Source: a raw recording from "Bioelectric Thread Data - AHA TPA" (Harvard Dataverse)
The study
The authors make fibrin threads seeded with human iPSC-derived cardiomyocytes (WTC-GCaMP6f line), meant to carry excitation between pieces of heart tissue, and test them by optical mapping in culture and in a perfused rat heart.

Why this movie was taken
It is one of several trials, paced at different rates or unpaced, on a single preparation, so the trials are not independent samples. Two linear engineered heart tissues (upright bars) are bridged by a thread (crossbar), day 2 of coupling. The left tissue is stimulated: 12 pulses, first at 0.29 s, then every 0.667 s (1.5 Hz), from the trigger channel; a stimulus does not imply a response. Left panel: raw fluorescence, grey (voltage dye di-4-ANEPPS). Right panel: -dF/F, 0-5%, black-purple-orange-pale yellow; bright means depolarised. The 409 frames of 20 ms, each averaged from 1 ms frames, cover the whole recording, 0-8.18 s. Scale is unknown. Change is measured against a 2 s running baseline, lightly smoothed and damped in dim areas. Motion is not corrected, so flicker at edges can be movement, and glow beside tissue can be scattered light. Use of a contraction blocker is not recorded.

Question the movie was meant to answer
When the left tissue is paced at 1.5 Hz, where and when do the two tissues and the thread change in voltage signal, and how does this relate to the stimuli?

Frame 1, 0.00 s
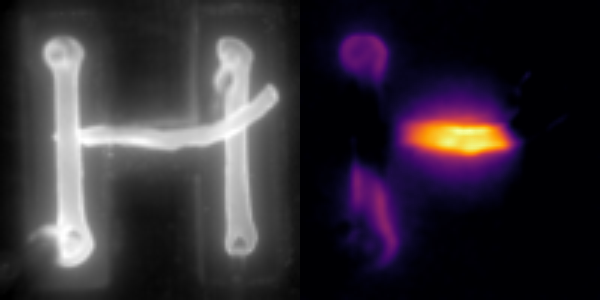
Two engineered heart tissues, each a bar of cardiomyocytes, are bridged by a fibrin thread seeded with human iPSC-derived cardiomyocytes, now on day 2 of coupling. In such muscle, an inward sodium current typically drives the upstroke, calcium current sustains the plateau, and potassium currents restore rest. Current passing through gap junctions brings each neighbour to threshold, so excitation can travel only where living cells have joined electrically. Pacing the left tissue tests whether the thread takes up that tissue's beat and hands it to the right tissue across two young junctions.

No recorded pulse has yet arrived, but the thread's cells are already strongly depolarised along most of the span between the tissues. The thread is therefore excitable and was activated before the first logged stimulus, either by its own pacemaking, common in immature iPSC-derived cardiomyocytes, or by an earlier beat from a neighbour; one frame cannot say which. The left tissue is also active: cells at its top and in its lower portion give a weaker signal, with a quiet stretch at the junction between them, which suggests two successive beats in different places, though one frame cannot show direction. The right tissue and the thread's overlying free end are dark, so depolarisation is not evident beyond the right junction. The halo around the thread is probably scattered light.

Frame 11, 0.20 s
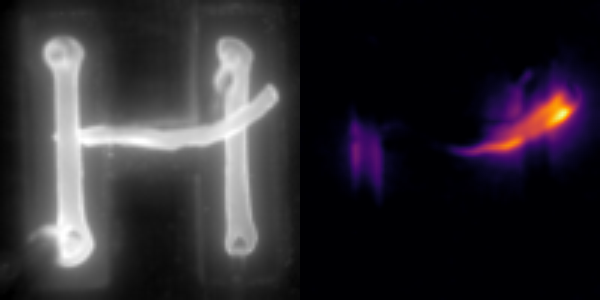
The thread is conducting an action potential away from the left tissue: its cells depolarise in sequence over the right junction and out to the free end, reached by about 0.20 s, while those nearer the left tissue have already repolarised. Each newly excited cell probably brings the next to threshold through gap junctions, with potassium currents restoring rest behind. The front takes about 0.13 s from the crossing to the free end, which suggests slow conduction through sparse or immature coupling. The lower edge of the span stays bright last, but the thread's outline is shifting slightly at the same time, so contraction probably explains that edge better than longer action potentials.

This order places the origin at or beyond the thread's left end, before the first logged pulse. The left tissue is carrying a beat of its own: a band of depolarised cells climbs from its lower portion and reaches the thread junction at about 0.14 s, while its top repolarises from the beat before. Both beats precede the first logged pulse, so this tissue was already active, perhaps paced before the recording began. The right tissue remains dark away from the crossing, where the faint glow is probably scattered light, so transfer into it is not evident.

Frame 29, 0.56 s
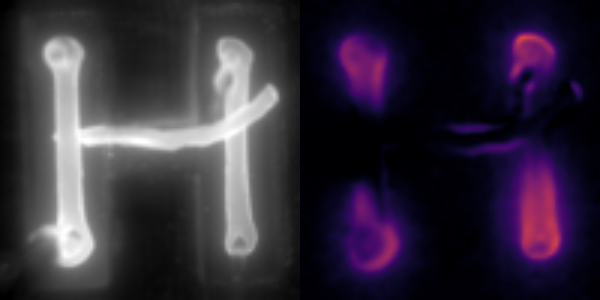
The thread has now handed its action potential to the right tissue. Cardiomyocytes beside the crossing depolarise at about 0.23 to 0.25 s, some 0.15 s after the thread's front passed over them, which suggests that this junction also charges its target slowly. Fronts then run both ways, reaching the upper end by about 0.44 s and the lower end by about 0.50 s. Cells near the crossing repolarise first, as expected of propagation from the junction, probably through gap junctions. This beat was already in the thread before the 0.29 s pulse, so that pulse did not cause it. The free end recovers from base to tip, whereas thin streaks along the span's edges persist and are probably movement.

In the left tissue, the wave that began before the pulse climbs past the junction and reaches the top by about 0.52 s. The adjoining thread cells, repolarised since about the start of the recording, do not answer it; they may still be refractory, or contact there may be poor. A separate signal appears at the left tissue's lower end by 0.38 s and spreads upward; its timing fits capture of the pulse, but one response cannot exclude spontaneous activity or movement.

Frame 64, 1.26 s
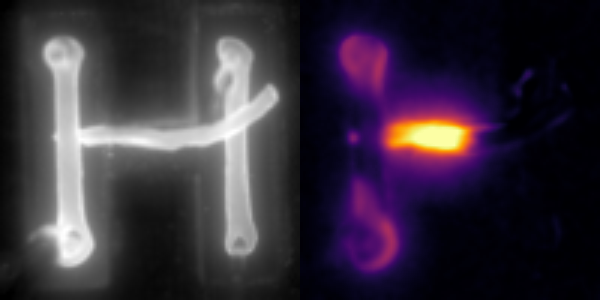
The left tissue is passing its beat into the thread. The wave that began at its lower end after the 0.29 s pulse climbs slowly, reaches the junction at about 0.8 s and continues to the top by about 1.2 s. The thread's cells beside the junction fire at about 1.06 s, roughly a quarter of a second after the wave reached them, and the front is past mid-span by 1.26 s, with repolarisation probably beginning behind it. This order fits gap-junctional transfer, with weak current charging the thread slowly to threshold, though a thread pacemaker firing by chance is not excluded.

The thread is therefore probably answering the first pulse, since the response nearest in time to the 0.957 s pulse is still confined to the left tissue's lower end. That second, similarly timed response strengthens the case for capture. A spot on the tissue's far side lights with the thread, probably its protruding stub. The right tissue has repolarised and awaits this beat; the unchanging streak on the span supports an artefact.

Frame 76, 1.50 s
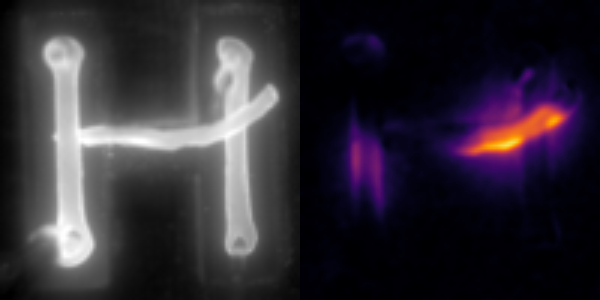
The thread is carrying its second action potential across the span and over the right tissue: its front leaves mid-span, reaches the crossing at about 1.4 s and nears the free end by 1.50 s. Behind it, cells recover in the order they fired, starting beside the left tissue. The span's lower edge again stays bright longest while the thread's outline shifts slightly toward its upper side, so this looks like contraction following the action potential rather than slower local repolarisation. Transfer to the right tissue is not yet clear, since the faint signal beside the crossing could be scattered light.

The two thread beats reach the free end about 1.3 s apart, roughly two pacing intervals. This would fit every-other-beat conduction or the thread's own rhythm; two beats cannot decide.

Meanwhile the left tissue's response to the second pulse climbs to the junction by about 1.5 s as its lower end repolarises, a latency similar to the first. The neighbouring thread cells look repolarised but may still be refractory, and show no new response.

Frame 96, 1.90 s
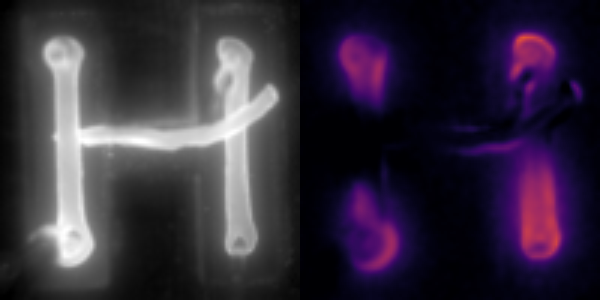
The thread has handed its second action potential to the right tissue, while the left tissue's second beat has passed the left junction without exciting the thread. In the right tissue, fronts leave the crossing both ways by 1.64 s, reach the upper end near 1.76 s and the lower by 1.84 s, and cells beside the crossing repolarise first. This repeats the earlier beat about 1.34 s later, two pacing intervals.

The left tissue's second wave climbs past the junction to the top by 1.90 s, but only a faint glow appears in the adjoining thread, no stronger than the scattered light beside it. That favours 2:1 block there, probably because thread cells are still refractory or the young junction supplies too little current, though an independent thread rhythm remains possible. The lower end responds by about 1.7 s to the 1.624 s pulse, a third similar latency supporting capture.

The span's persisting lower edge is paired with darkening along its upper side, the pattern expected when a contracting thread shifts sideways.

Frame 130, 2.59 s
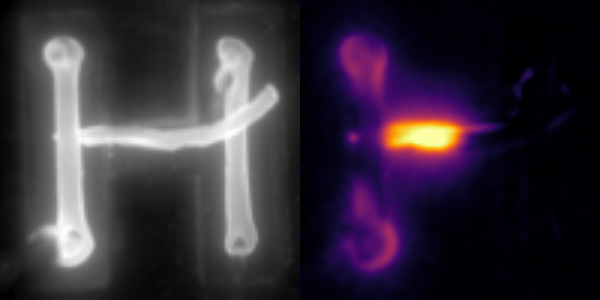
The left tissue is handing its third beat to the thread, one beat after failing to do so. The wave that followed the 1.624 s pulse reaches the junction at about 2.15 s, but the adjoining thread cells are still quiet at 2.37 s. They fire at about 2.4 s, and the front is past mid-span by 2.59 s. This delay of about 0.27 s, the same as at the first transfer, suggests that weak gap-junctional current charges the thread slowly to threshold. The cells, resting since their last beat, have probably recovered enough excitability to respond.

The thread has again fired about 1.34 s after its last beat, with one left wave blocked in between, which strengthens 2:1 conduction. An independent rhythm of similar period is less likely but not excluded; the beat already present at 0.00 s could reflect pacing before the recording.

The right tissue has repolarised and awaits this beat, while the left tissue's lower end responds by 2.47 s to the 2.29 s pulse.

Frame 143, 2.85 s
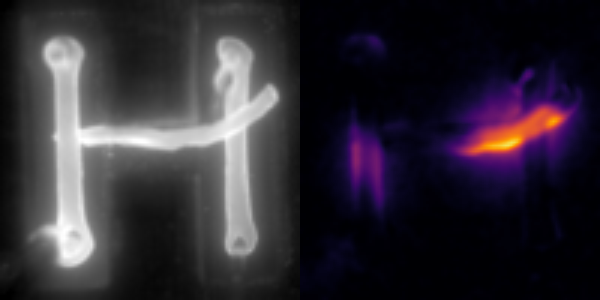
The thread is carrying its third action potential over the right tissue, while the left tissue's fourth wave arrives behind it at the left junction. The thread's front moves at a fairly even pace from past mid-span to the crossing by about 2.75 s, and nears the free end by 2.85 s. Cells behind it repolarise from the left junction outward. This repeats the previous passage about 1.34 s later, again close to two pacing intervals. The lower edge of the span again stays bright longest as the thread's outline shifts, which again points to contraction. Transfer to the right tissue is not yet evident.

In the left tissue, the top has nearly repolarised from the third wave. The response to the 2.29 s pulse leaves the lower end and reaches the junction by about 2.85 s. The adjoining thread cells, repolarised only about 0.1 to 0.2 s earlier, remain quiet. If 2:1 block holds, lingering refractoriness would probably make them miss this wave, but the next frames must show that.

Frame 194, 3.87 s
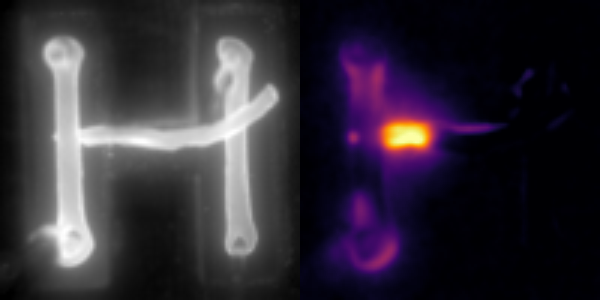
The left tissue has again failed to excite the thread with one beat and succeeded with the next. Its fourth wave passes the junction by 3.01 s and reaches the top by 3.37 s while the adjoining thread stays quiet, as expected if those cells were still refractory. The fifth wave, following the 2.957 s pulse, reaches the junction by about 3.53 s. Thread cells remain quiet at 3.69 s but are strongly depolarised by 3.87 s, with the left stub lighting too. This repeated long delay fits weak coupling current slowly bringing rested cells to threshold. Locking at two pacing intervals now recurs, making a chance thread rhythm less likely.

Meanwhile, the right tissue received the thread's third beat: fronts ran both ways from the crossing by 3.01 s, reached both ends by 3.19 s, and left mostly the ends depolarised at 3.37 s. The span's bright edge switches from lower to upper while the thread is quiet, supporting movement rather than prolonged action potentials.

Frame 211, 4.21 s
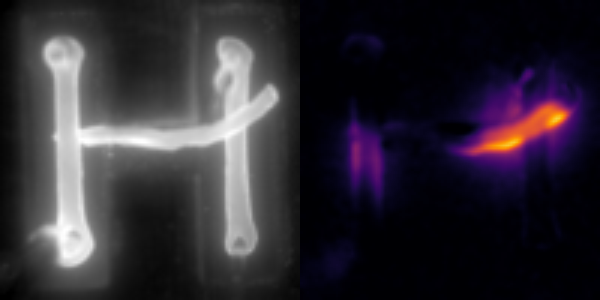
The thread is carrying its fourth action potential over the right tissue, again about 1.35 s after the last, while the left tissue's sixth wave arrives at the left junction behind it. The thread's front leaves mid-span, reaches the crossing at about 4.09 s and nears the free end by 4.21 s. It travels about a third more slowly while it lies over the right tissue than along most of the span, perhaps because the resting cells there draw off depolarising current. In other cardiac cultures a strand leading into a larger mass loses current in this way (PMC4201087), though a change in the thread's own coupling could do the same. Transfer into the right tissue is not yet evident, since the faint signal above the crossing could be scatter or movement.

The left tissue's top repolarises from the fifth wave, as the response to the 3.624 s pulse climbs past the junction by 4.21 s. The adjoining thread cells repolarised by about 4.05 s and remain quiet. They may still be refractory, but because earlier transfers were delayed, this quiet does not yet establish block.

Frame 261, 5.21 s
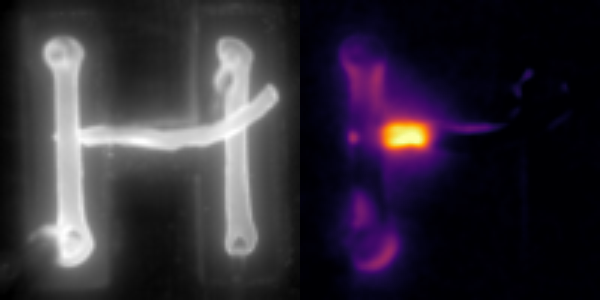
The left tissue has again missed one handoff and made the next, so 2:1 transfer now covers seven paced waves: the first, third, fifth and seventh are followed by thread beats, and the second, fourth and sixth are not. The sixth wave climbs to the tissue's top by 4.55 s while the adjoining thread stays quiet, which settles the block left open at 4.21 s. The seventh, following the 4.29 s pulse, reaches the junction by about 4.87 s. Thread cells are still quiet at 5.05 s but strongly depolarised by 5.21 s, about 1.34 s after the same stage of their last beat. By then the left tissue beside the junction looks largely repolarised, so transfer probably succeeds late in its action potential, with little margin.

The right tissue meanwhile took up the thread's fourth beat: fronts left the crossing both ways by 4.37 s and reached both ends by 4.55 s, and it had nearly recovered by 4.87 s. The left tissue's lower end is already answering the 4.957 s pulse.

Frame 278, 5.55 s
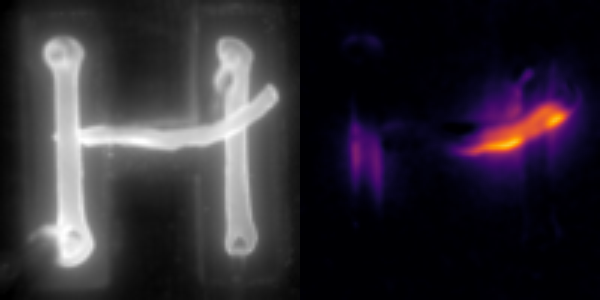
The thread is carrying its fifth action potential from the left junction over the right tissue. Its front passes mid-span by about 5.3 s, reaches the crossing at about 5.43 s and nears the free end by 5.55 s, 1.34 s after its last passage. It again slows while over the right tissue. That weakly supports electrical loading by resting cells there, though a change in the thread's geometry or coupling could do the same. Thread cells beside the left tissue repolarise by about 5.37 s. The left stub fades with them, supporting its identity as thread. Transfer to the right tissue is not yet evident.

In the left tissue, the seventh wave reaches the top and largely repolarises. The eighth, from the 4.957 s pulse, reaches the junction by 5.55 s. The adjoining thread cells recovered less than 0.2 s earlier and remain quiet; 2:1 conduction predicts a miss, but delayed transfer is still possible.

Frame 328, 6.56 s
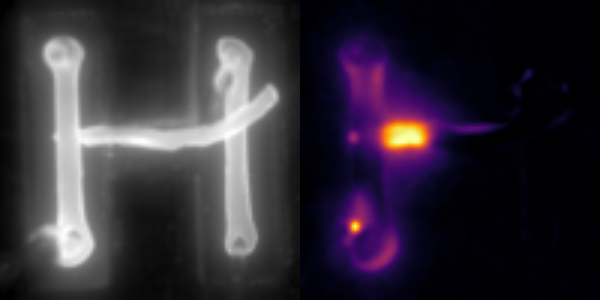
The left tissue has repeated its miss-then-handoff pattern. Its eighth wave passes the junction by 5.71 s and reaches the top by 5.89 s without an adjoining thread response, confirming the block predicted at 5.55 s. The ninth, following the 5.624 s pulse, reaches the junction by about 6.2 s. The thread's cells are still quiet at 6.40 s but strongly depolarised by 6.56 s, about 1.35 s after a similar stage of their last beat. Five thread beats now follow alternate paced waves, which fits delayed transfer into rested cells at a weak junction.

The right tissue took up the thread's previous beat: fronts leave the crossing both ways by 5.71 s, reach both ends by 5.89 s, and it has largely recovered by 6.22 s.

After the 6.29 s pulse, the left tissue's lower end responds again, now with a focal spot that appears by 6.40 s and strengthens. None of the earlier beats lit this site to a comparable degree, so a local shift of the tissue is likelier than a cell cluster that suddenly responds several times more strongly.

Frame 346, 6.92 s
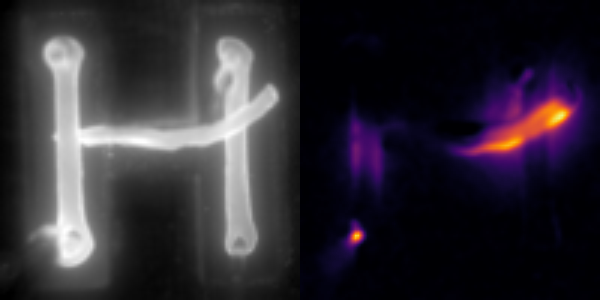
The thread is carrying its sixth action potential over the right tissue, while the left tissue's tenth wave arrives at the left junction. The thread's front reaches the crossing at about 6.80 s and nears the free end by 6.92 s, close to 1.35 s after its last passage. It is again slowest over the crossing and then picks up along the free end, as expected if the resting right tissue loads the thread where they touch, though thread geometry could do the same. Transfer into that tissue is not yet evident.

The left tissue's top recovers from the ninth wave. The tenth, from the 6.29 s pulse, reaches the junction by about 6.8 to 6.9 s. Adjoining thread cells, repolarised since only about 6.7 s, remain quiet; refractoriness would predict a miss, but delayed transfer is still possible.

The focal spot at the left tissue's lower end slides along its margin and outlasts its neighbours' repolarisation, and fluorescence at that site has not returned to its earlier level, so movement is now much likelier than a strongly responding cell cluster.

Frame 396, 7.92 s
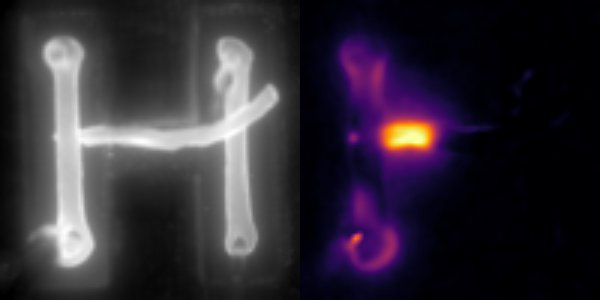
The left tissue has repeated its miss-then-handoff pattern. Its tenth wave passes the junction by 7.08 s and reaches the top by 7.26 s without exciting the adjoining thread, confirming block. The eleventh, following the 6.957 s pulse, reaches the junction at about 7.5 s. Thread cells are still quiet at 7.76 s but strongly depolarised by 7.92 s, about 1.35 s after their last comparable stage. Six thread beats now follow the odd-numbered paced waves.

At 7.76 s the depolarised band already lies mostly above the junction, so the thread fires as its neighbours repolarise. The junction delay, steady at 0.27 s for four transfers, has crept to about 0.29 s, as weak coupling near failure might do. In a sister trial at this rate it grew to 0.30 s, after which the eleventh wave failed to cross and the thread stayed silent; at 1 Hz every wave crossed. That makes an entrained thread pacemaker less likely than delayed transfer.

The right tissue again follows the thread: fronts run both ways by 7.08 s, reach both ends by 7.26 s and have largely gone by 7.58 s. The lower left end answers the final, 7.624 s pulse; the focal spot there persists between beats, further favouring an artefact.

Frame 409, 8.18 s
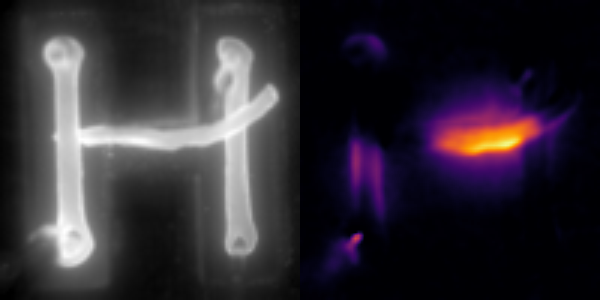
The thread is carrying its seventh action potential to the right tissue, about 1.34 s after the last passage, as the left tissue's final wave reaches the left junction. The front passes mid-span by about 8.0 s and is over the crossing by 8.18 s. It slows a little as it comes onto the crossing, as in earlier beats, which fits electrical loading by resting right-tissue cells or a repeatable change in thread geometry. Behind it, cells beside the left tissue repolarise by about 8.1 s, and the left stub fades with them.

The left tissue's twelfth wave nears the junction by about 8.14 s while the adjoining thread is quiet. A miss is predicted, but the recording ends before this, or transfer of the seventh beat into the right tissue, can be seen.

Overall, the left tissue answered all 12 pulses, while six thread beats followed the odd-numbered ones. The right tissue followed each completed thread beat. This supports 2:1 transfer at the left junction. An entrained thread pacemaker is not fully excluded here, but it fits poorly with sister trials, where the thread followed every beat at 1 Hz and fell silent when a transfer failed.

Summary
The left tissue's cardiomyocytes answer each pulse at their lower end within about 0.1 s, and a slow wave climbs to the thread junction about 0.5 s after the pulse, then to the top by about 0.9 s. The thread fires only after alternate waves. Its cells beside the left tissue fire at about 1.06, 2.41, 3.75, 5.09, 6.44 and 7.79 s, 1.34 s apart, and intervening waves pass without a response. A seventh action potential, already in the thread at 0.00 s, and a left wave that the thread missed at about 0.14 s preceded the first logged pulse but fit the same rhythm, so pacing was probably under way before recording. Each beat runs from left to right over the crossing; every one followed long enough then appears in the right tissue about 0.15 s after the thread's front passes, with fronts spreading both ways (for example by 0.44 to 0.50, 1.64 to 1.84 and 7.08 to 7.26 s). This pattern fits weak coupling, probably gap-junctional, at the left junction, where thread cells still refractory from one beat miss the next wave. The right tissue therefore beats at half the paced rate.

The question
The movie answers this largely. Timing and order are clear: the left tissue responds to all 12 pulses at 1.5 Hz, while the thread and right tissue fire at about 0.75 Hz. Thread firing beside the left tissue at 3.87 s, its front over the right tissue at 1.50 and 5.55 s, and right-tissue fronts by 1.84 and 7.26 s show the sequence. The thread beat at 0.00 s cannot belong to a logged pulse. Cause is inferred: 2:1 transfer is the best reading. Sister trials on this preparation support it: at 1 Hz the thread followed every left beat, and in two unpaced trials it fired only after a neighbouring tissue. An entrained pacemaker is unlikely but not ruled out by this movie alone. The last frame, 8.18 s, ends before the seventh transfer or twelfth wave resolves.

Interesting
First, the thread fires about 0.27 s after the left wave reaches the junction, as its neighbours repolarise, and the delay creeps to 0.29 s by the last transfer. In a sister trial it grew to 0.30 s, then a transfer failed and the thread stayed silent. This resembles coupling close to failure; acute grafts in rabbit hearts show 2:1 to 4:1 ratios and, in at least one case, lengthening delays, attributed there to field effects rather than gap junctions (PMC12477673). The delay is well supported; whether gap junctions or fields carry it is not. Blocking gap junctions, or cutting the left junction while leaving the pieces touching, would separate them.

Second, the left tissue's wave travels at about half the speed of the right tissue's front. At 1 Hz, with both beating at the same rate, the left speeds up but remains about a third slower, so rate explains only part; poorer coupling may explain the rest. I am fairly sure of the difference. Pacing the right tissue at 1.5 Hz, then staining connexin 43, would test this.

Third, the thread's front is slowest over the crossing, by about a third in each beat, and picks up in the free end. Resting right-tissue cells may draw off current, as where a strand meets a larger mass (PMC4201087), but thread geometry or mixed signal from the tissue beneath could do the same. The slowing is repeatable; confidence in its cause is low. Mapping at 1 ms before and after removing the right tissue would test it.

